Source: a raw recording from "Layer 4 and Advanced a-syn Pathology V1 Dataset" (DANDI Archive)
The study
Mice had alpha-synuclein preformed fibrils, which seed Lewy-like aggregates, injected into primary visual cortex (V1), and neuronal calcium was later imaged there in vivo. Scnn1a-Cre:GCaMP8s mice were imaged 3-6 months after injection to follow layer 4; a Thy1-jRGECO1a set covers advanced pathology.

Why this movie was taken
It is one of many runs in the collection, a spontaneous activity run in live mouse 1778, 3 months after injection, 400 um deep in V1. The file does not say whether this mouse got fibrils or was a control. Two-photon imaging of GCaMP8s, mainly in layer 4 excitatory neurons, brightens when they fire; aggregates are not labelled. Left: fluorescence, fixed contrast. Right: rise above each pixel's 30th percentile in this clip, same field, 0% (black) to +69% (white); fine speckle is noise and embossed edges are tissue motion. The clip is 150 frames, 0 to 59.6 s, from raw frames 1510-2109 of 3000 (10 per s), 4 averaged per frame, so fast events are blurred. Frames were rigidly aligned (largest shift 9 px), shrunk and smoothed. Scale not recorded; view may be rotated or mirrored. The excerpt was not chosen for its content.

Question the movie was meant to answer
What spontaneous activity do the labelled neurons in this field show, and how is it distributed across cells and time?

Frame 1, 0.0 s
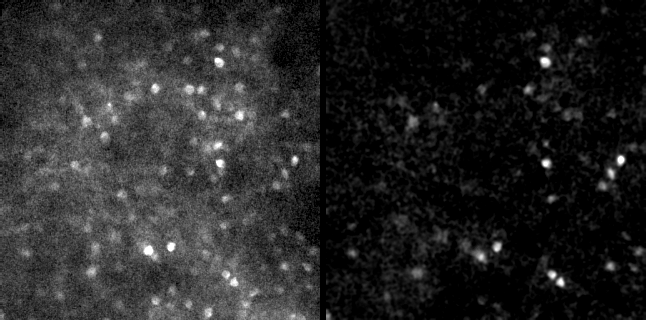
Excitatory neurons in primary visual cortex, mostly layer 4 cells, are firing sparsely in a live mouse. Layer 4 normally takes in thalamic visual input, amplifies it through recurrent excitation under inhibitory control, and passes it mainly to layer 2/3. When a neuron spikes, calcium enters through voltage-gated channels and binds GCaMP8s, so its soma brightens within tens of milliseconds and fades more slowly as calcium is pumped out. This run probes the circuit's spontaneous activity, since alpha-synuclein aggregates might alter excitability or synapses. This animal's treatment is unknown and aggregates are unlabelled, so no abnormality here can be assigned to pathology.

At this moment, roughly a dozen of the many visible somata stand clearly above their own baselines, scattered across the field, including two touching neurons that are raised together. Several somata that look bright in raw fluorescence show little rise, so their brightness probably reflects high indicator expression or steady calcium rather than a current burst. The diffuse glow between cells is probably neuropil and out-of-focus tissue, and it is only weakly raised, giving no sign of a field-wide population event. One frame cannot tell whether the active cells started together or are at different stages of decay.

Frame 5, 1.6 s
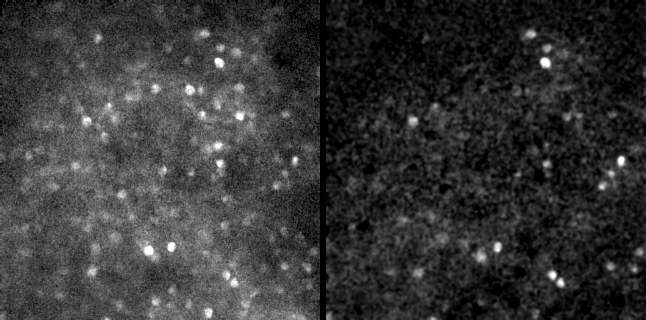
The active neurons are following separate time courses, so the set of raised cells is turning over gradually rather than switching together. A soma right of centre loses about half of its GCaMP8s rise over 1.6 s, and the neuron below it drops to about a third of its starting level by then, probably because their spiking slowed and calcium was being cleared. Meanwhile, one neuron at the upper edge brightens from about 0.8 s, and another between it and a persistently active cell dips and then rises by 1.6 s, consistent with new spiking.

The touching pair and several other cells stay raised throughout. After a few spikes, GCaMP8s usually dims within about a second, so steady firing could hold them up. But the rise is measured against each point's own low level in the clip, so a cell that is simply better centred in this imaging plane would also look steadily raised; only their ups and downs are good evidence of firing. The tissue between somata brightens diffusely, perhaps from neuropil activity, while most somata do not join in, so there is still no sign of a synchronous burst.

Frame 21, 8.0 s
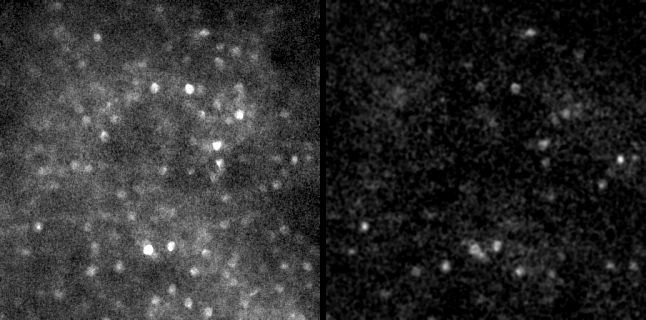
Until 6.8 s the neurons keep changing on separate schedules. One strongly active neuron near the upper edge loses about half of its GCaMP8s rise by 2.8 s, recovers around 4.4-4.8 s, then fades almost to baseline by 5.6 s, which suggests separate bouts of spiking. A lower-left neuron climbs to a peak around 4.4-6.0 s. In a cluster of three near the right edge, one neuron stays raised while its neighbours peak at different times, so proximity does not make them fire as a unit. The touching pair dims together and partly rebounds by 6.8 s, from shared input or overlapping signal.

The change between 6.8 and 8.0 s is different: the pair and the lower-left neuron drop sharply, new somata appear elsewhere, and the tissue glow falls, all within about a second. Calcium clearance could dim cells, but even faint, inactive somata are exchanged for others, so the brain is moving and a slightly different depth is coming into focus. The new somata therefore cannot be counted as newly firing.

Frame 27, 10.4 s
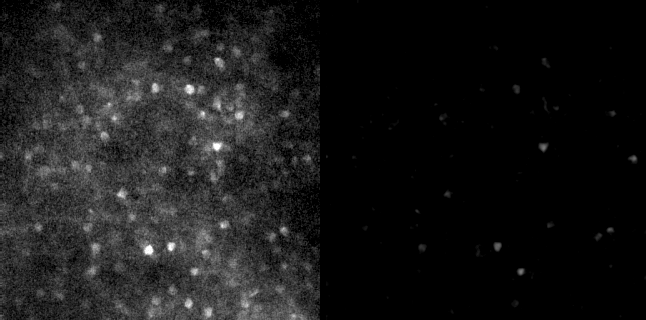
The imaging plane is still settling, so the neurons' own activity is hard to separate from cells sliding into and out of focus. A bright soma right of centre builds its GCaMP8s rise to a peak near 9.2 s and then eases back. A lower neuron, beside the brightest soma, strengthens over 8.0-9.2 s, while another below it peaks earlier, at about 8.4 s. These staggered peaks fit separate spiking bouts, although the drift may set part of their rise. The right-edge and lower-left somata that stood out at 8.0 s fade over about a second, through calcium clearance or because they are leaving focus.

At 10.0 s several scattered somata become prominent within one frame, which could look like a brief shared activation. By 10.4 s, however, most have weakened and one near the right edge has given way to a differently placed pair of profiles. The faint, inactive somata change with them, so a brief excursion in depth is more likely than coordinated firing followed by silence. The glow between cells has been falling since about 7 s and is lowest at 10.4 s, from the new plane, falling neuropil activity or both.

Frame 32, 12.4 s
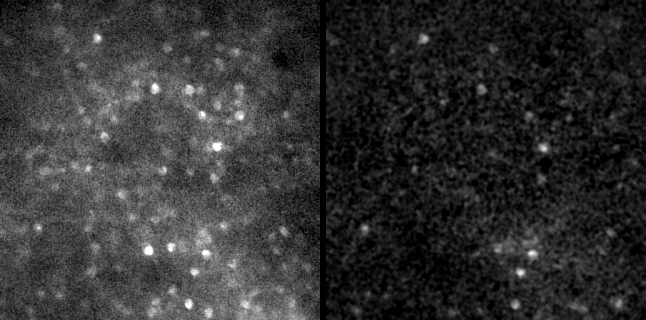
One neuron in the lower field starts a new bout of activity at the end of this interval. Its soma is faint until 12.0 s, then jumps well above baseline by 12.4 s while the steadily raised neuron just below it hardly changes. A rise this fast and local fits a burst of spikes flooding the soma with calcium better than a depth shift, which should alter neighbours too. That lower neighbour and the brightest soma right of centre stay raised throughout, probably through continued firing.

The tissue glow recovers across the field between 10.4 and 11.2 s and then persists, from returning neuropil activity or returning focus. An upper-left soma appears during this recovery, as another near the upper edge fades, so its onset is less certain, although it remains raised. One right-edge neuron peaks near 11.2 s and fades over about a second, consistent with calcium clearance. A hazy patch beside the newly active neuron strengthens from 11.6 s, perhaps local neuropil or out-of-focus cells. Most somata still do not join in.

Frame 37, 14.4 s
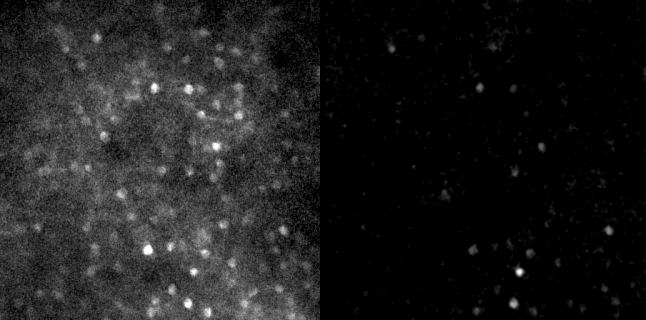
Activity in the lower field passes between neighbouring neurons without recruiting the whole population. The neuron that jumped at 12.4 s loses about a third of its GCaMP8s rise by 12.8 s, then holds a lower level until 14.0 s, as a brief burst followed by weaker firing would produce. In that same step, two somata on its left brighten together. The smaller fades almost to baseline by 14.0 s and the larger declines more slowly. They may share an input, but with a slight sideways shift of the tissue in that frame, movement could also contribute. The steadily raised neuron below does not dim and later strengthens, which favours continued firing there, while a cell below it strengthens until about 14.0 s.

The upper-left and lower-left neurons fade, probably as their spiking slows. At 14.4 s the tissue glow collapses and several somata dim together. The arrangement of somata stays the same as in the frames before, so this collapse is not clearly a depth shift; a shared drop in neuropil activity, which also contaminates the somatic signals, is at least as likely. Coordinated silence of the cells themselves is not shown.

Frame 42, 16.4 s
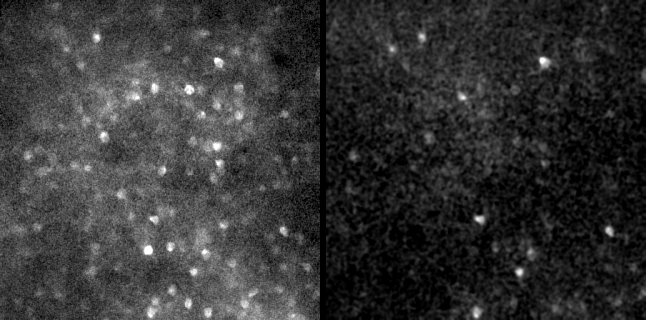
Activity passes between neurons in overlapping bouts, some of them returning. The upper-left soma that had just faded, beside another already active, rebounds to a GCaMP8s peak around 15.2-15.6 s, then partly fades, as when a new burst ends and calcium is cleared. The brightest soma in the lower field rises and falls over nearly the same period, while a cell above it appears at 14.8 s, dips at 15.6 s and is strongest at 16.4 s, consistent with renewed spiking. An upper-right neuron jumps in the last step and a more central one strengthens, just as another near the bottom finishes fading. The right-edge neuron and a steady lower one stay raised, probably through continued firing.

The tissue glow returns by 14.8 s, ebbs by 15.6 s and rises broadly by 16.4 s, strongest in the upper and central field. The somata in view do not change with it, so neuropil input is probably fluctuating and could help recruit the latest cells. Few somata join, so this is at most partial coordination.

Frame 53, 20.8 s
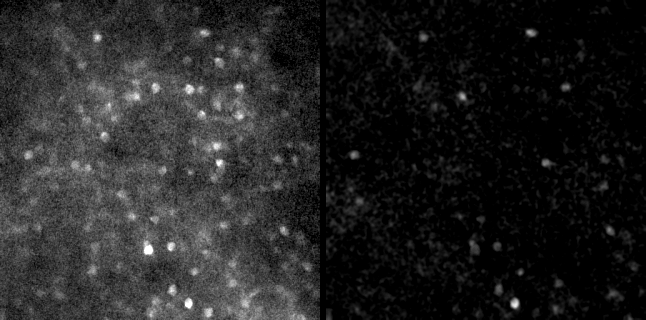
The neurons active at 16.4 s end their bouts at different times, and others take over. The upper-right neuron loses most of its GCaMP8s rise by 17.2 s and is near baseline by 18.0 s, as expected when a short burst stops and calcium is cleared. The tissue glow is still broadly raised at 17.2 s, which weakens the idea that neuropil input was driving that cell. Two lower neurons fade over about three to four seconds, one with a partial rebound at 18.4 s, suggesting that a few further spikes prolonged its bout.

The upper-central, upper-left and right-edge neurons never go quiet. The upper-central and right-edge cells dip around 18.4 s, and all three are stronger at 19.2-20.0 s, perhaps through shared input. A neuron at the bottom climbs from about 19.2 s and is the strongest by 20.8 s, while one at the upper edge brightens more slowly, and a left-hand neuron and one right of centre peak near 20.4 s, all consistent with new spiking. The bottom neuron climbs on as the glow collapses at 20.8 s. The somata in view stay the same through that collapse, so lower neuropil activity is likelier than a depth shift; it is not clear evidence that the cells fell silent.

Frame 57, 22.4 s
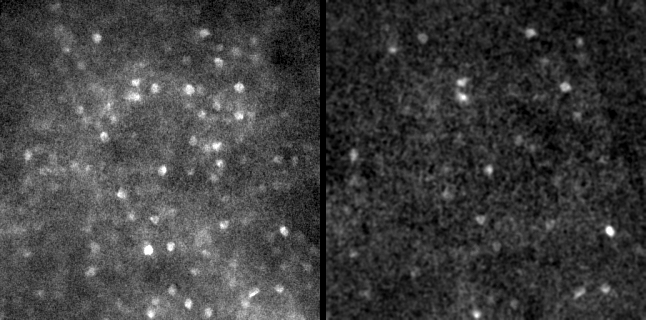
Several neurons fire short, staggered bouts while the glow between cells is low, so individual cells can become active without a broad rise in neuropil signal. The upper-edge neuron peaks at 21.2 s and then only partly declines, whereas the bottom neuron fades far toward baseline by 22.4 s, as expected when spiking stops and calcium is cleared. At 21.6 s one neuron in the upper right and another on the left peak, then lose most of their GCaMP8s rise within about 0.8 s, consistent with brief bursts.

The right-edge neuron, which had dipped to about a third of its peak by 21.2-21.6 s, rises steeply at 22.0 s and is the strongest cell by 22.4 s, probably through renewed spiking. Two adjacent upper somata strengthen over the same period, the lower one leading, so they may share input. The central neuron also rises over these frames. The tissue glow lifts across the field at 22.4 s, after the right-edge and upper cells have begun to rise, and the somata in view are unchanged, so returning focus does not readily explain their gains; shared neuropil drive remains possible.

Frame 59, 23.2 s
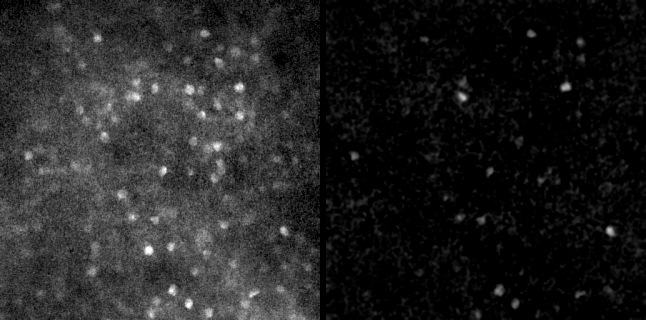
A few neurons stay active as the glow around them collapses, so their signals do not simply follow the field-wide background. Of the two adjacent upper somata, the upper one weakens at 22.8 s and loses more than half of its GCaMP8s rise by 23.2 s, while the lower keeps much of its own. Any shared input therefore did not sustain both equally; the upper cell probably slowed its spiking first. The upper-right neuron strengthens at 22.8 s while the glow is still high, then remains clearly raised, consistent with renewed firing. The right-edge neuron eases from its peak, as calcium clearance would produce.

The glow drops mainly between 22.8 and 23.2 s. The upper of two neighbouring bottom somata strengthens against that fall, which new spiking would explain, while its partner hardly changes. The elongated profile and the central neuron dim with the glow. The arrangement of somata is otherwise the same before and after, so a fall in shared neuropil activity fits this drop better than a depth shift.

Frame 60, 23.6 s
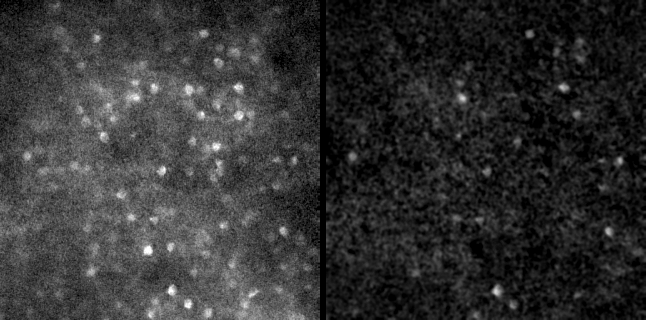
The glow between cells returns across much of the field within 0.4 s, but the neurons do not rise with it, so this is not a population burst. Neuropil activity has probably recovered. The somata do shift together slightly sideways, so the tissue is moving, but the same cells remain in view, which argues against a return of focus as the main cause.

Against this background, the lower of the two adjacent upper somata, the upper-right neuron and the left-hand neuron all keep their GCaMP8s rise, consistent with continued firing or calcium not yet cleared. The right-edge neuron keeps easing from its peak. Of the two bottom neighbours, the upper strengthens further while the lower weakens slightly. The first has therefore probably been spiking, while the second remains uncertain.

A different soma, higher along the right edge, becomes clearly raised in this one step, and one below the upper-right neuron brightens modestly. Either could be new spiking, but with the tissue moving, their onsets need later frames to confirm.

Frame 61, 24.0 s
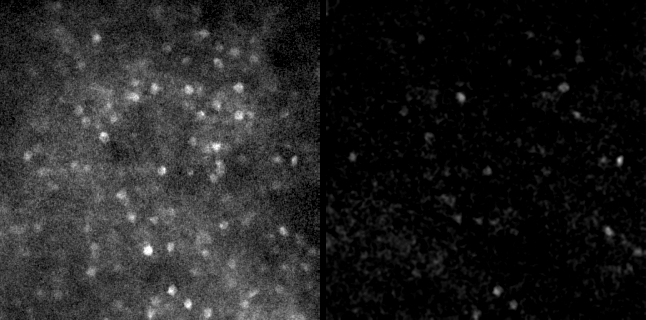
The higher right-edge neuron is probably starting a bout of spiking: its GCaMP8s signal rises further and becomes the strongest in the field while most others weaken. This supports the onset suspected at 23.6 s, although its narrowed outline means that sideways movement may contribute.

The glow between cells collapses again, most completely in the upper and central tissue, with a faint remainder at lower left. It has fallen, recovered and fallen within about a second while the same somata stayed in view, so repeated movement through focus does not explain it well. A neuropil signal shared across the field, switching faster than most somatic bouts, is the likelier source, though the movie cannot exclude other causes of a diffuse brightness change.

The lower of the two upper neighbours keeps much of its rise, so its calcium remains high, probably through continued firing. The upper-edge neuron drops almost to baseline, and the upper-right, lower right-edge and stronger bottom neurons dim. Slowing spikes and calcium clearance could explain this, and loss of the overlying glow removes part of every cell's signal, so it is not evidence of shared silencing.

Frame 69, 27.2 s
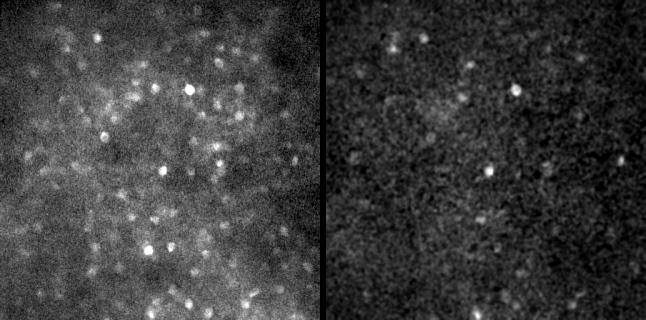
Neurons continue to fire in overlapping bouts, and two well-separated cells become strongly active at the end. The higher right-edge neuron peaks at 24.4 s, then declines but remains raised to 27.2 s, supporting the bout suspected earlier. By 25.2 s a left-hand neuron and another further left have brightened; both fade over the next two seconds, consistent with slowing spikes and calcium clearance. Their signals outlast the collapse of tissue glow at 25.6-26.0 s, so they do not simply follow the background.

As the glow returns at 26.8 s, two upper-left somata brighten together, one much more abruptly; that one has already dimmed somewhat by 27.2 s. Shared input is possible. An upper-central neuron, which had a brief separate rise at 25.6 s and was back at baseline by 26.4 s, climbs again from 26.8 s, and the central neuron jumps about threefold between 26.8 and 27.2 s while most somata do not. New spiking is the likelier cause, and their similar timing could reflect shared input or chance. A hazy patch between active cells may be local neuropil or out-of-focus somata.

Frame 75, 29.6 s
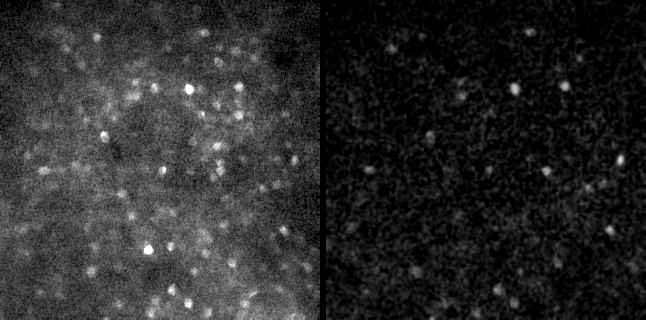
The two neurons that jumped together before 27.2 s now part ways, so if a shared input started them, it did not hold them in step. The central neuron peaks at 27.6 s, loses about 40% of its GCaMP8s rise by 28.0 s, then holds that lower level until about 29.2 s before fading, as a strong burst followed by weaker firing would produce. The upper-central neuron stays near its maximum until about 28.4 s before easing, probably through longer strong firing.

Others take over in sequence. The left-hand neuron peaks at 28.4 s and falls to about half over the next second. The upper-right neuron builds from 27.6 s to a peak at 28.8 s, a climb that suggests repeated spiking. The higher right-edge neuron strengthens again from 28.0 s, and a cell below it rises by 28.8 s.

The tissue glow swells around 28.4-28.8 s, then falls back by 29.6 s. The somata in view are the same before and after, so this rise and fall probably reflects neuropil activity more than a depth shift, and it accounts for part of the late dimming. A neuron right of centre, raised since 28.8 s, persists through that fall, consistent with real activity.

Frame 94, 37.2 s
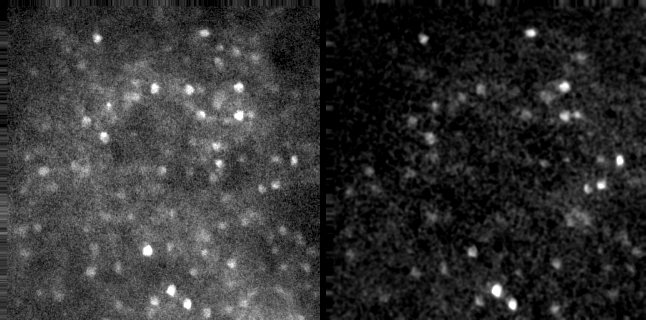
Two neighbouring bottom neurons go through two bouts of activity together, but neither consistently leads. The lower one is stronger at 30.8 s and both stand out at 32.0 s. They dim by 33.6-34.8 s as calcium is probably cleared, then the upper one recovers first, and both are strong by 37.2 s. Shared input or a mutual connection could explain this. Their first bout survives the collapse of tissue glow at 32.0 s, which favours real spiking over background, while many other somata dim.

Elsewhere, activity moves to different cells. The upper-left neuron rises by 33.6 s and stays raised, whereas an upper-central neighbour of the earlier active cell peaks near 34.8 s and fades. The higher right-edge neuron climbs from 32.0 to 34.8 s and stays high, consistent with sustained firing.

By 37.2 s the upper-edge neuron and two adjacent pairs toward the right sharpen together. One member of the right-edge pair was already rising at 36.0 s, but the tissue has shifted sideways, so a depth change may exaggerate this apparent co-activation.

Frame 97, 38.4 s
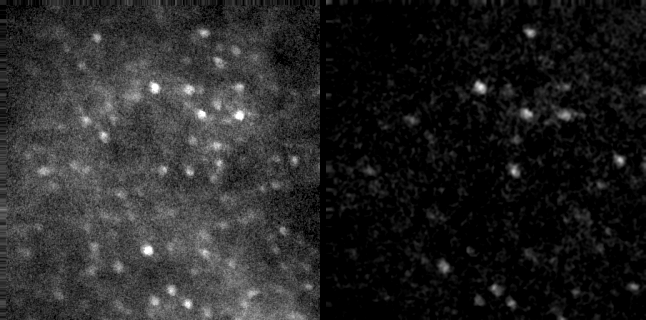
Activity moves from the bottom and right-hand neurons to cells in the upper and central field, in staggered steps. The two bottom neighbours stay strong until 37.6 s, then lose much of their GCaMP8s rise together by 38.0 s, while the glow between cells is still up. Their shared bout therefore probably ended because both slowed their spiking and cleared calcium. The right-edge pair fades over the same period. The upper-right cells do not act as a unit: the upper one drops by 38.0 s, while the one below it peaks at 37.6 s and weakens mainly at 38.4 s.

Meanwhile, the upper-central neuron climbs to a peak near 38.0 s and stays high. One below and to its right strengthens through 38.4 s, and a neuron near the centre emerges at 38.0 s and brightens further. These multi-step rises suggest continued spiking. The last gains come as the glow collapses and profiles blur, so a depth shift may exaggerate them and deepen the final dimming elsewhere.

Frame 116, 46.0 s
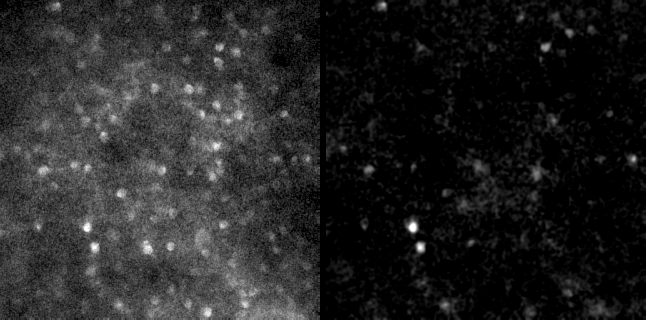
The view of the network changes from a right-hand group of neurons to a few on the left, mainly because the brain moves and a different depth comes into focus. At 39.2-39.6 s, three upper-right somata and the right-edge neuron are strongly raised while the glow between cells is only modestly up; shared drive is possible, though the tissue is already shifting sideways and blurring some profiles. From 40.4 s much of the soma pattern, including faint and inactive cells, gives way to another, and by about 42 s it has settled there and stays. The right-hand cells' loss of signal is therefore not evidence that they stopped firing.

Two lower-left neighbours and a left-hand neuron appear with that shift, so neither their onset nor their standing brightness shows spiking. Their changes within the new plane say more: the lower neighbour is stronger at 42.4 s, the upper one strengthens through 43.6 s and leads at 46.0 s, and the left-hand neuron peaks at 44.0 s and weakens. An upper-right soma brightens at 43.6 s and fades within about a second, probably a short bout. The glow is lowest at 41.6-43.2 s, and its partial recovery later, without broad recruitment, may be neuropil activity.

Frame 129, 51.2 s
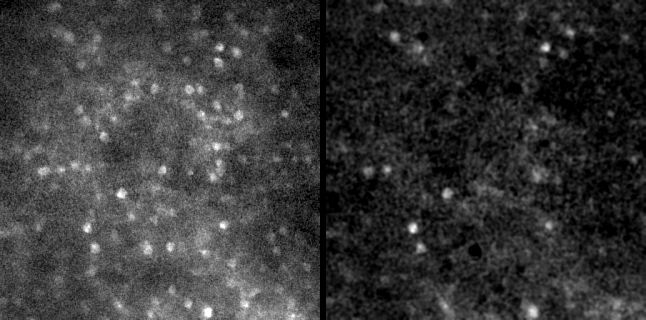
A left-of-centre neuron fires a sustained bout while the glow between cells is low: its GCaMP8s rise jumps by 48.8 s, peaks near 49.6-50.0 s and then fades as calcium clears. Two adjacent upper-right somata brighten in the same period but diverge. The lower one weakens by 50.4 s while the upper stays at its peak, so the upper probably kept spiking longer. A neuron in the lower right builds from 49.6 to 50.4 s and outlasts them.

The upper of the two lower-left neighbours stays raised throughout, but the lower one is strong when the glow is low (46.0 and 48.0-49.6 s) and much weaker when it is high. The rest of the soma pattern drifts slightly over the same frames, so small depth changes probably contribute to its swings alongside any spiking.

By 51.2 s the glow rises across the field without broad recruitment, probably from neuropil activity. One soma in the lower field even sits as a dark hole in it. That cell has been dimmer in fluorescence since the depth changed, so it is probably only partly in focus; it may be quiet as well, but this does not show it.

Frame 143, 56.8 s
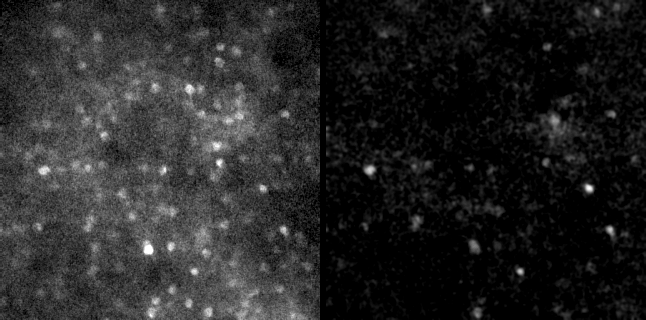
Activity appears to pass from the lower-left neighbours to a scattered group of neurons mostly on the right, but the imaging plane is slowly drifting back at the same time, which would produce the same exchange. The upper neighbour stays strongly raised until about 54.0 s and fades by 56.0 s, whereas the lower one peaks at 52.4 s and is nearly quiet by 54.8 s. Slowing spikes could explain both, yet other somata of the same plane, including faint ones, recede with them.

A right-hand neuron stays modest until 54.8 s, then more than triples by 56.0 s, too fast for that drift, so new spiking is likely. A small lower soma climbs from 54.8 s more gradually, and its rise is less certain. Both outlast the glow's fall at 56.8 s. A lower-right neuron has two bouts, near 53.2 and 56.0 s, and the far-left neuron recovers after dimming at 54.8 s, both consistent with renewed firing. The central neuron brightens slowly to 54.8 s and then halves.

The soma that was a dark hole is clearly raised by 56.0 s, partly because it has come back into focus; its paired bright and dark edges on the way point to movement. A hazy patch right of centre also persists, perhaps local neuropil activity.

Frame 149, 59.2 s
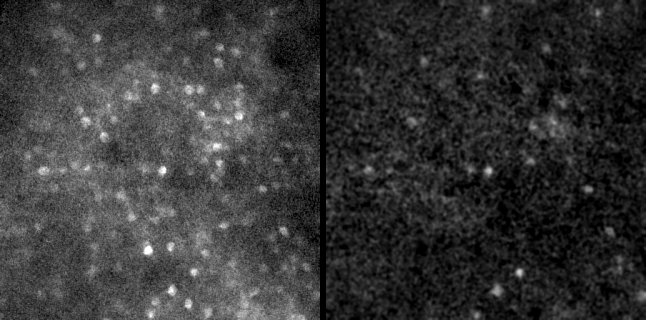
Activity passes from one scattered set of neurons to another, and the cells fade on their own schedules. The brightest lower soma surges by 57.2 s, peaks at 57.6 s and is back near baseline by 58.8 s, as expected when a short burst ends and calcium is cleared. This rise and fall is much faster than the slow drift of the plane, so the cell is very probably firing. The far-left neuron begins to drop at 57.6 s and is low by 58.0-58.4 s, then lingers weakly, while the right-hand and lower-right neurons decline more gradually. The small lower soma instead peaks around 57.6-58.0 s and stays raised, probably through longer spiking.

The central neuron, quiet at 57.6 s, re-emerges at 58.0 s, jumps by 58.4 s and remains active, consistent with new spiking. A lower neuron shows two bouts, near 58.0 and 59.2 s. The glow between cells rises broadly from 58.4 s, probably from neuropil activity, yet most somata do not join in. Firing therefore remains sparse and largely asynchronous as the clip ends.

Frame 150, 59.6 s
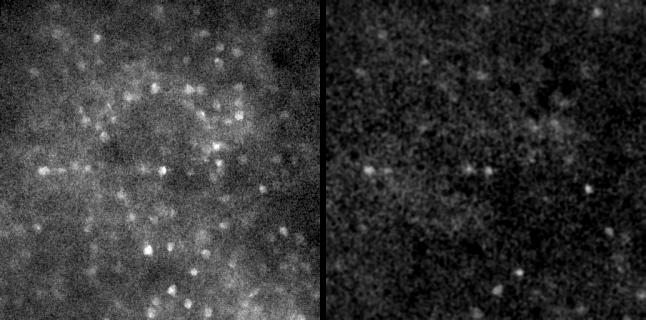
The population stays sparsely active to the end, with some neurons gaining calcium as others lose it. The far-left neuron strengthens again after lingering weakly, its right-hand neighbour brightens modestly, and a soma just left of the central neuron becomes distinct. Renewed spiking could explain these gains. The central neuron eases over the same step, so the two adjacent cells are not rising as a unit. All four lie along nearly one scan line and some somatic profiles change in the upper left, so brief tissue movement could contribute.

A left-hand soma above this row drops almost to baseline within 0.4 s, and two lower neurons dim, as slowing spikes and calcium clearance, or a focus change, could produce. The right-hand neuron strengthens again. Across the clip, the best-supported pattern is sparse, scattered bouts of about a second to several seconds, with occasional partial co-activation but no clear field-wide event. Two changes of imaging plane, around 7-11 and 40-44 s, with a slow return after that, mean that cells which stay raised or vanish for many seconds cannot be read simply as firing or silent.

